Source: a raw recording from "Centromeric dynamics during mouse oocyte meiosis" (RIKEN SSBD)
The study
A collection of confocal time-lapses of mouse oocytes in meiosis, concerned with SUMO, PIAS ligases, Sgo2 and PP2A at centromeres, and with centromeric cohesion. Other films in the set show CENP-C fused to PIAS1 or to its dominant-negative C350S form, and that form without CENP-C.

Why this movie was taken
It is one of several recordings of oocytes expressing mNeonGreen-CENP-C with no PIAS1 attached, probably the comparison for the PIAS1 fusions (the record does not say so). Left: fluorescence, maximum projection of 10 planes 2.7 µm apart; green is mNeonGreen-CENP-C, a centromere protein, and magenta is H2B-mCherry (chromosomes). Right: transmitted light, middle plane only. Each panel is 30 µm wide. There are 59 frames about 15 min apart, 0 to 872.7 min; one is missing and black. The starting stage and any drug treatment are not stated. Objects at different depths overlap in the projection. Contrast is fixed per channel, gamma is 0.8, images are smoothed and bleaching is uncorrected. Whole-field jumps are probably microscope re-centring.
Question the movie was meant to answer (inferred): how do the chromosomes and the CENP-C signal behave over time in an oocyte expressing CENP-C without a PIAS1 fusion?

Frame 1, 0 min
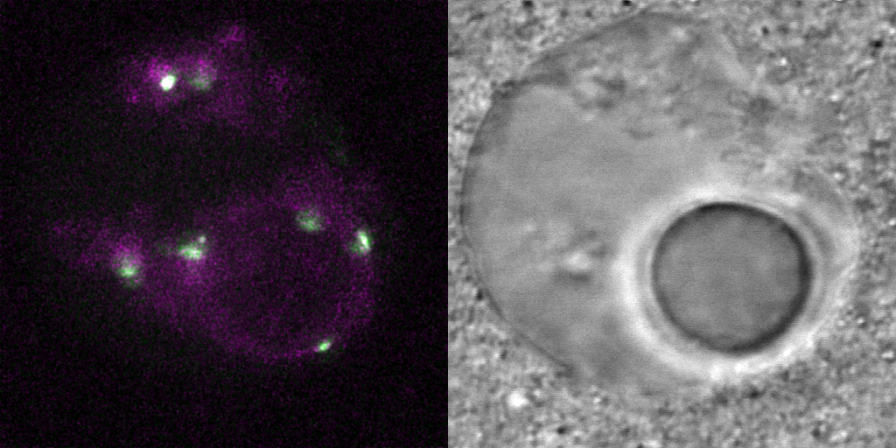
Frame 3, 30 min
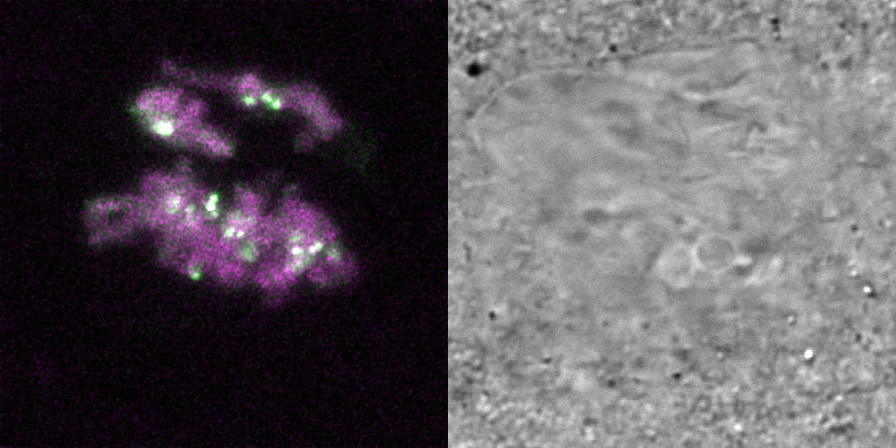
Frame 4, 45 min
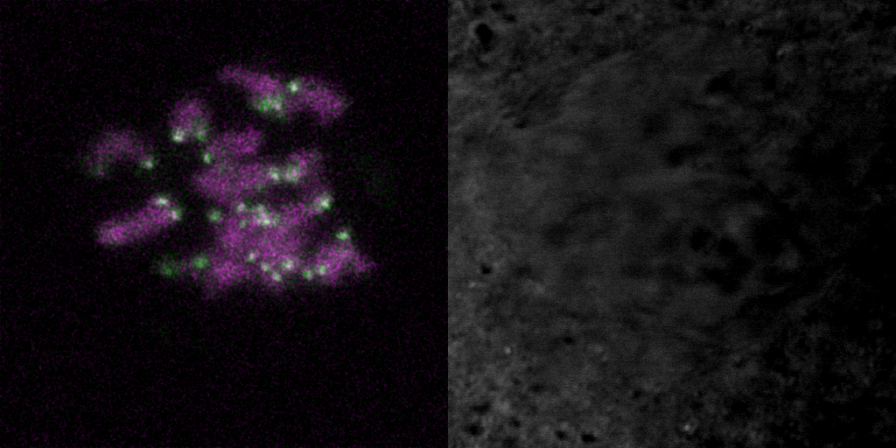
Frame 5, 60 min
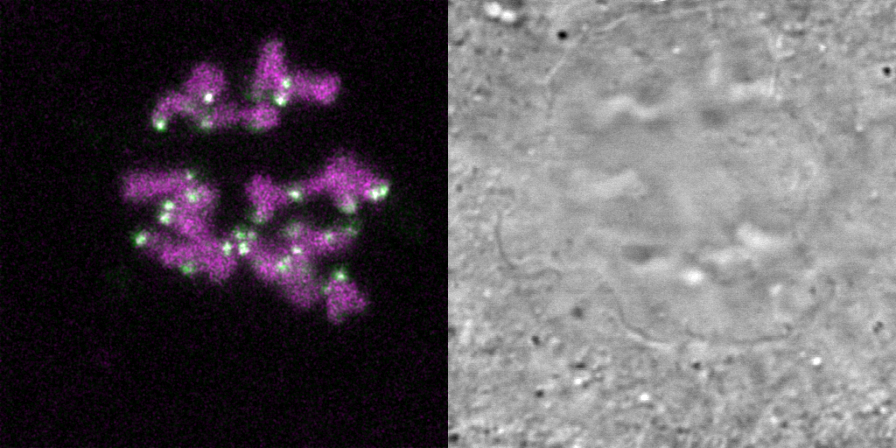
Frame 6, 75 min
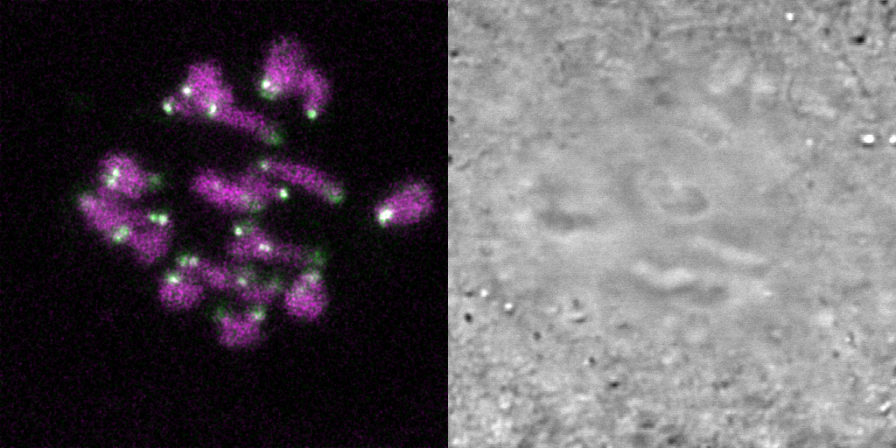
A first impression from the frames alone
A kinetochore protein reporter faintly marks structures that behave like acentriolar poles. A dim band in the CENP-C channel follows one nuclear edge at 15 min, and from 271 min faint patches face each other across the chromosomes and turn with the spindle. H2B is not seen there, so these are not stray chromosomes. Established: acentriolar microtubule-organizing centres fragment and regroup in this way in mouse oocytes. Unexplained is why the CENP-C channel shows them: specific binding, transport of excess protein along microtubules, or autofluorescence. If the protein is there, PIAS1 fused to CENP-C could also add SUMO at poles, which matters for reading the related films.

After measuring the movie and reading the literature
Chromosome-anchor reporter also faintly marks egg spindle poles
In two of three mouse eggs filmed with a fluorescent version of CENP-C, a protein that normally sits where chromosomes attach to the spindle, faint extra patches also mark the two ends of the spindle and turn with it; what the patches are was not tested.

Mouse oocytes lack centrioles. Their poles form from acentriolar microtubule-organizing centres (MTOCs) that stretch on the nuclear envelope around its breakdown, fragment, and regroup into two poles (PMC4501430). CENP-C is an inner-kinetochore protein used as a kinetochore marker. The first reader thought its reporter also marks poles.

What was not tested comes first: no pole marker, no mNeonGreen-alone or uninjected oocyte and no endogenous CENP-C staining are available.

The observation is real. Single brightened frames show a band at the nuclear edge at 15 min, dispersed pieces, then caps beyond both sides of the chromosomes. In the main movie patches are found in 42 of 42 usable frames from frame 17. Their axis lies a median 7.4 degrees from the bivalent axis, measured from H2B, as the spindle turns by more than 90 degrees. In L16, a second oocyte of the same day, the median is 10.9 degrees, with 17 of 18 frames within 30. Spindle-aligned stacks are bright at the poles, not the equator. The patches are faint, about 3.4% of integrated kinetochore signal, and are not chromosomes, although a small red excess is always present.

It is not general. A third CENP-C oocyte, L7, from another day, is negative in 6 of 6 frames, where pasted copies of the patches were mostly or always recovered. So the count is 2 of 3 CENP-C oocytes. PIAS1(dn)-CENP-C L22 (0/13) and PIAS1(dn) L12 (0/27) are negative too. Those negatives speak against autofluorescence of equal brightness, if settings were equal and the display gain estimates hold. L22 also carries CENP-C, however, so its negative speaks partly against CENP-C binding; with its dimmer kinetochores only 6 of 13 frames would have revealed a proportional signal.

The best reading is that some reporter associates with MTOC material in these two oocytes (55-60%). Autofluorescence, envelope remnants and transport from kinetochores remain. An early perinuclear band precedes the spindle, but its continuity with the later caps is inferred, and before breakdown the patches project slightly inside the nuclear disc, so I no longer claim a cytoplasmic position. SUMO ligase at poles is not supported: L22 is inconclusive and L27 unusable.

The source paper was not found. The nearest case is CENP-V at MTOCs and poles (PMC8586017), an unrelated microtubule-binding protein. Papers using CENP-C fusions in mouse oocytes do not mention poles in the passages read. Pericentrin co-labelling with an mNeonGreen-alone control would decide.

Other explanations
1. Autofluorescence of pole material or nearby organelles (about 15%). For: faint; small red excess at the patches in both oocytes; seen on one day only. Against: same-day L12 0/27 and L22 0/13, with the spike-in limits above; equal acquisition settings are assumed from date and timing.
2. Nuclear-envelope remnants or membrane carrying the protein (about 12%). For: first band follows the envelope and projects just inside the disc edge. Against: compact caps at the spindle ends for more than 9 h; not excluded.
3. Excess reporter moved off kinetochores along microtubules (about 10% as sole cause). For: known for checkpoint proteins in HeLa cells (PMC3030593). Against: a perinuclear band is already there at frames 1-2, before a spindle; but that the early band becomes the later caps is inferred, not tracked.
4. Noise, projection, display or averaging artefact (<5%): see tried_and_rejected.
5. mNeonGreen tag alone: L12 carries the tag on another protein and is negative, at moderate sensitivity; mNeonGreen alone was not filmed.
6. First reader's extension, SUMO ligase at poles in PIAS1-CENP-C films: not supported. L22 0/13, inconclusive; L27 not testable.

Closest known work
Nearest: PMC8586017 (opened, passages): CENP-V-GFP in mouse oocytes on chromosomes, on MTOCs (gamma-tubulin) at GVBD, and at poles later. Same: centromere-named reporter at MTOCs/poles. Differs: CENP-V binds microtubules and is not an inner-kinetochore protein. Left as new: the CENP-C reporter at the poles, in 2 of 3 oocytes, unmarked.
PMC4319955 (opened, passages): EGFP-PLK1 at both MTOCs and kinetochores; CENP-C fusions used as kinetochore marker, no pole signal mentioned in passages seen.
PMC4501430 (opened, passages): MTOC ribbons on the envelope, fragmentation, regrouping; no CENP-C in passages seen.
PMC3030593 (opened, passages): dynein transport of kinetochore proteins to poles in HeLa; CENP-C not mentioned in passages seen.
PMC7253481 (opened, passages): tdTomato-CENP-C in mouse oocytes as kinetochore marker; no pole signal mentioned in passages seen.
PMC13679647 (opened, passages): mNG-CENP-C rescue in mouse oocytes, scored on chromosome spreads; poles not described in passages seen.

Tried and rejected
Withdrawn on re-check: that the L16 bar lies on or just outside the nuclear rim (it projects 1.2-1.8 um inside); that L7 was weakly testable (it is a negative); that the L16 patches vanish at segregation (at frame 34 a faint patch remains, then focus, framing and chromosome brightness change).
Stray chromosomes: rejected, green/red about 7/2 at patches against about 13/86 on chromosomes.
Random background or drift: rejected by axis tests and shifted controls in two oocytes.
Maximum projection: it could superpose objects at other depths and place a patch inside or outside the nucleus, so depth is not claimed; it would not by itself make paired patches that turn with the spindle. Averaging: single frames show them. Fixed display and gamma affect brightness ratios, not positions.
Detector false positives occur on L27's cloudy cytoplasm (2/6). Photon-transfer gain is only a bound.

